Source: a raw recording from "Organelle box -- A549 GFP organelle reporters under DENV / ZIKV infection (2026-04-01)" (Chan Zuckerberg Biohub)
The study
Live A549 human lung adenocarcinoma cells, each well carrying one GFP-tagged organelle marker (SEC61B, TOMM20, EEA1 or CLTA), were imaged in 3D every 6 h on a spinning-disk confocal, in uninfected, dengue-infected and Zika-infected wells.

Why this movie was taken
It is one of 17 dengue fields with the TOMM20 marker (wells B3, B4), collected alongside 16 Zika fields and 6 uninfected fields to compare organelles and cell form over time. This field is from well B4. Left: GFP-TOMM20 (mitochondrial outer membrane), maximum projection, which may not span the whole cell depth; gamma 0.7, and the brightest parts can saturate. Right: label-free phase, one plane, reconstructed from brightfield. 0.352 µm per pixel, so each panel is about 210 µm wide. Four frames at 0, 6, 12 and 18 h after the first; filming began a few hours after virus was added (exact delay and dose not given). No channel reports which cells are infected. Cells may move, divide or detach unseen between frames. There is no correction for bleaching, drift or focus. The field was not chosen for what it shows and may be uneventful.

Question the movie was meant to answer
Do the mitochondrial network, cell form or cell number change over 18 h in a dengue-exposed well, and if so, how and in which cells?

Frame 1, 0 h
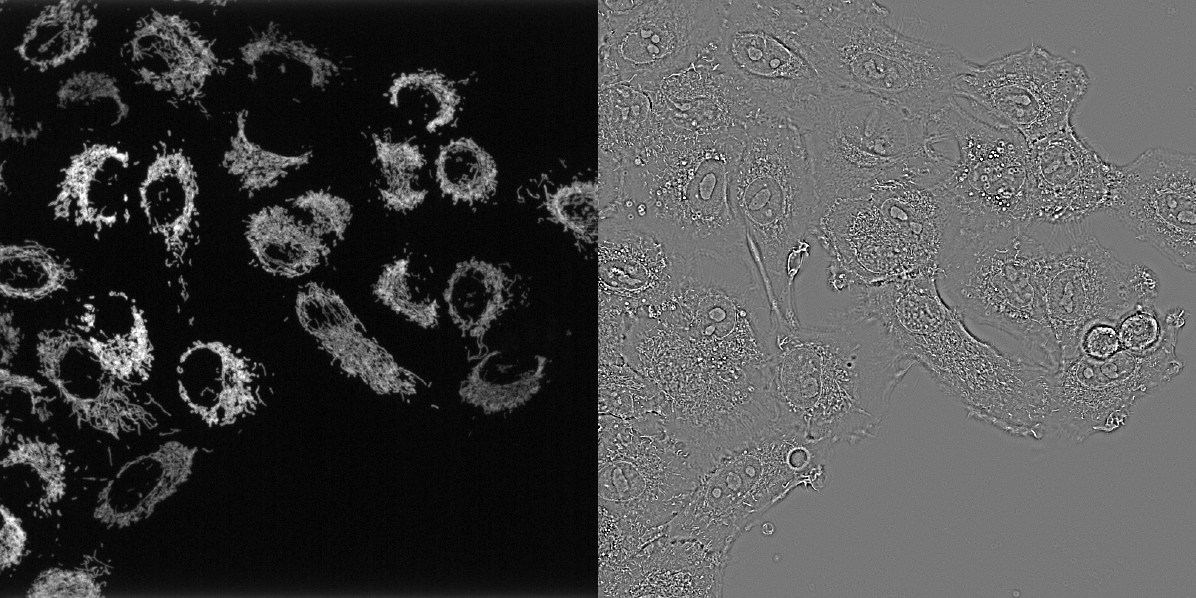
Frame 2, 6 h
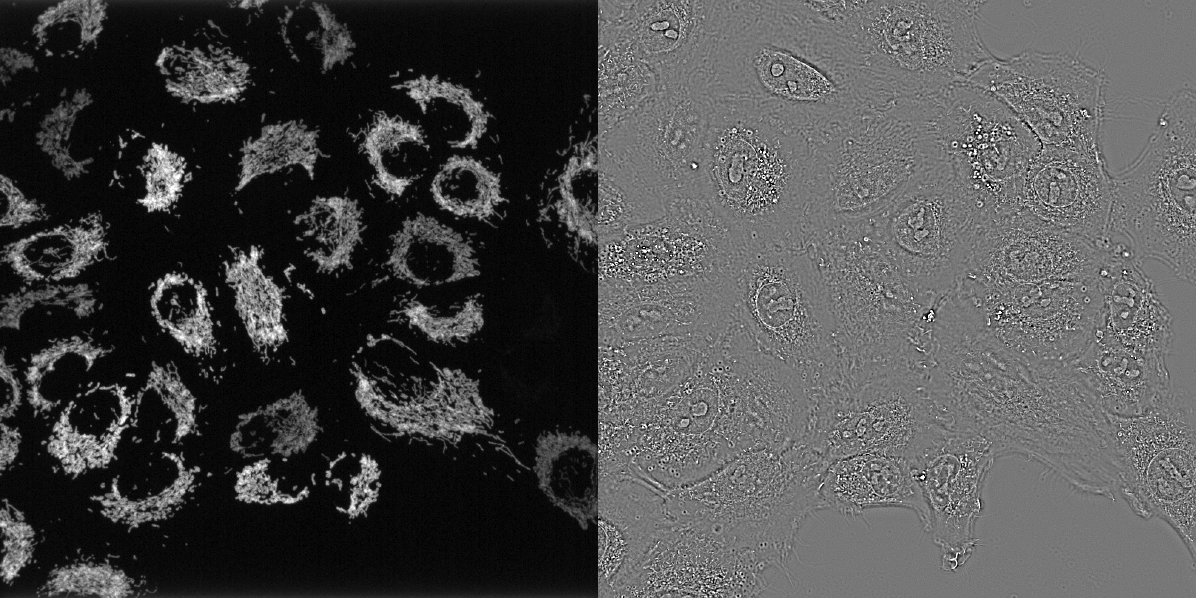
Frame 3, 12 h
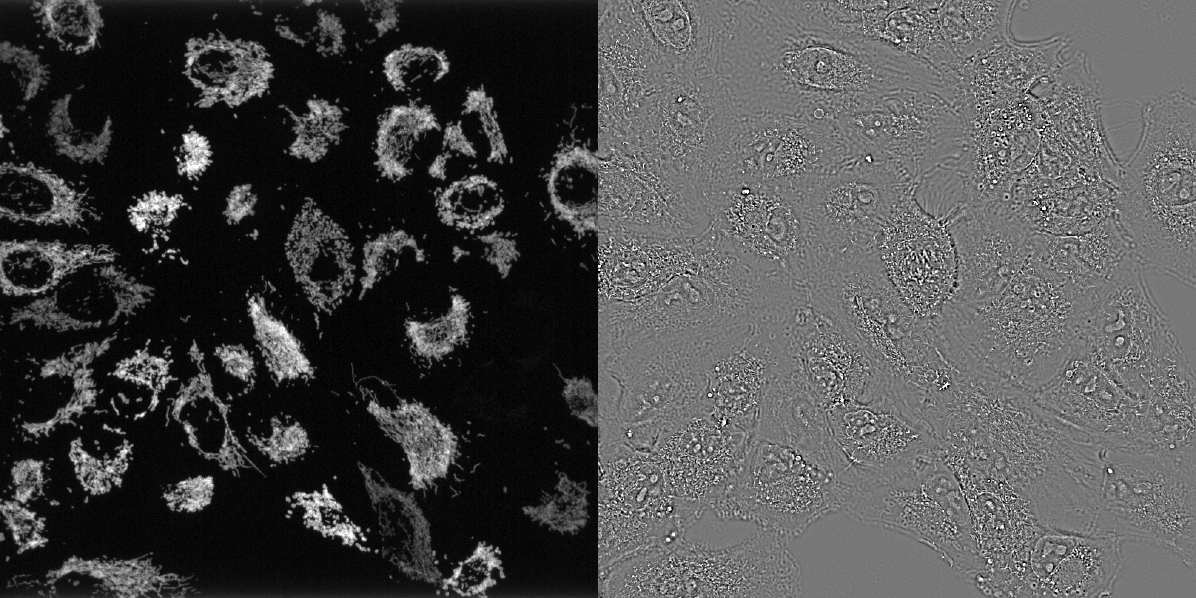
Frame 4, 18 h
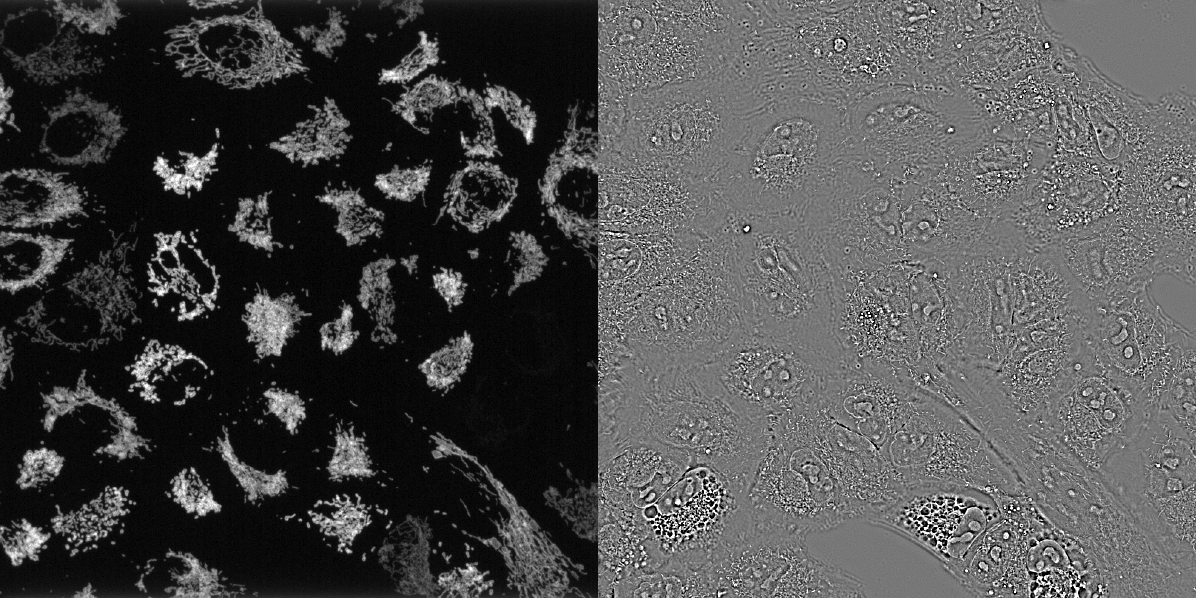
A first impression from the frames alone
Three cells fill with round, low-density vacuoles within one 6 h interval. At 18 h three separate cells are packed with round vacuoles, mostly about 1-3 µm wide, that were not evident at 12 h; some nuclei look indented. Most neighbours are spared, and the cells are not all in contact. Similar timing in non-adjacent cells fits a staged intracellular process such as flavivirus remodelling of the ER, which is established for Zika; applying it to dengue here is inference. Swollen endosomes, macropinosomes in edge cells and non-viral stress remain possible. The earlier notes report no cell packed like this in two uninfected fields, which is too few to assign a cause.

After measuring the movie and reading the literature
Three cells in a dengue-exposed well become foamy
Between 12 and 18 hours of filming, three of roughly 40 cells in one dengue-exposed field filled with dark, probably fluid-filled bubbles while keeping their mitochondria; a known flavivirus type of cell damage could explain this, but nothing in the movie shows that these cells are infected, and the full effect was not seen in two other dengue fields.

What is not tested comes first: no channel shows infection, no ER or endosome marker is present in these cells, the movie ends before their fate is known, and the full effect was absent from both other dengue fields opened. Cause and mechanism are therefore inference.

What is seen: between 12 and 18 h, 3 of roughly 40 cells (counted by eye) change from ordinary granular cytoplasm to a foam of round dark vacuoles. Two cells have about 49 segmented bodies each; the third, cut by the frame edge, has 28. Median diameters are 1.3-1.5 µm, the largest 3.3 µm. Round holes in the field go 11, 2, 5, 48. Nuclei are pushed aside or scalloped.

Measurements against specificity: other infected fields reach 53-58 holes and an uninfected one 45, and the cluster score singles out this frame at thresholds 80 and 90 but ties at 70 and fails at 60. The distinction between packed living cells and the dying or blebbing cells elsewhere was made by eye.

Could the processing have made it? Background and saturation are stable and neighbours look normal, so a frame-wide fault is unlikely. Phase is one reconstructed plane; reconstruction can sharpen rims and reverse small droplets with focus, so low density is probable, not proven. GFP is a maximum projection, so mitochondria above or below a vacuole can overlap it. TOMM20 is lower in the dark bodies than between them (52 v 77, 61 v 97, 53 v 82) and lower than in 4 px shift controls, narrowly in A. I did not run this in ordinary cells, so it shows retained mitochondria and argues against swollen ones, no more. Fragmentation was not established.

Repetition: 0 of 2 other dengue fields, 0 of 1 Zika (two cells with a few dark vacuoles), 0 of 2 uninfected from one well. Two of the three cells may descend from cells close together at 6 h, so three independent events are not shown. One cell had, at 12 h, a round body ringed by mitochondria against its nucleus, which could be a replication compartment or a Golgi zone.

Best explanation, about 45%: ER dilation as a flavivirus cytopathic effect; endosome or macropinosome swelling 30%, non-viral stress 20%. The nearest papers opened are a review of Zika ER-derived vacuolation (PMC6971992) and electron microscopy of vacuolized dengue-infected glioblastoma cells (PMC10476378). The record has no paper. What remains new is a live view in dengue-exposed A549 cells of a known kind of damage. The SEC61B and EEA1 wells, a blinded count in all conditions and viral antigen staining would decide.

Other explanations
1. Endosome/macropinosome or lysosome swelling, infection-triggered or spontaneous: about 30%. For: round, probably fluid vacuoles; A549 carries KRAS G12S and can undergo methuosis with a drug (PMC9267113); two cells near the gap edge. Against: A is away from the main gap; none in two uninfected fields with many edge cells. Test not available here: EEA1 wells.
2. Non-viral stress or early dying cells: about 20%. For: small number, possible relatedness of B and C, no full repeat in other dengue fields, dying and blebbing cells elsewhere. Against: A-C remain spread, with nuclei, nucleoli and mitochondria present at 18 h.
3. Lipid droplets or optical contrast inversion: about 4%. For: droplets change sign with focus in these reconstructions; one plane only; no lipid dye. Against: bright granules and nucleoli in the same frame; bodies up to 3 µm that deform nuclei.
4. Swollen mitochondria: about 1%. Against: TOMM20 shows dots and tubules, not rims round each vacuole, and is lower inside.

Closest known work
Nearest opened for this virus family and phenotype: PMC6971992 (passages), a review describing time-lapse and EM work (Monel 2017) on ER-derived vacuoles and paraptosis-like death in Zika-infected cells. Same: many cytoplasmic vacuoles in live cells. Differs: Zika, ER origin shown, infection known. Monel 2017, PMC5470047: tried, not in the open collection, known only through citing papers.
Nearest opened for dengue: PMC10476378 (passages), DENV3 isolate in U251 glioblastoma; EM shows several vacuolized cells and enlarged ER, read by its authors as suggestive of apoptosis. Differs: cell line, fixed EM, no time course.
PMC7508361 (passages): Zika in human myoblasts, paraptosis-like vacuolation by EM at 48 h.
PMC8121593 (passages): dengue co-culture raises vacuolated blood monocytes (82.5 v 24.1% at 24 h), linked to TNF-alpha; other cell and mechanism.
PMC11496782 (opened): label-free phase of Japanese encephalitis virus in Vero cells; dark oval perinuclear bodies matched to convoluted membranes; resembles at most the round body in C.
PMC10754076 (passages): perinuclear ER replication compartments in Zika and dengue, not vacuoles.
PMC9267113 (passages): drug-induced methuosis in A549; supports the rival.
Left as new: only a live, label-free 12-18 h view in dengue-exposed A549, 3 cells, infection unproven.

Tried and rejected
Display, focus or saturation artefact: rejected for the event as a whole, though contrast sign is not fully secured. Whole-field dark-blob count and local variance: not specific; other infected and uninfected fields score as high. Cluster score: stands out at thresholds 80 and 90, ties at 70, fails at 60. Mitochondrial fragmentation: skeleton lengths inconsistent and blurred by crowding, not claimed. Lineage: no secure trace for A, tentative for B and C. Not run: the GFP-in-holes test in ordinary cells, a blinded count over all fields, segmentation of all cells. A folder other7 was in the sandbox without my opening it; I did not use it.

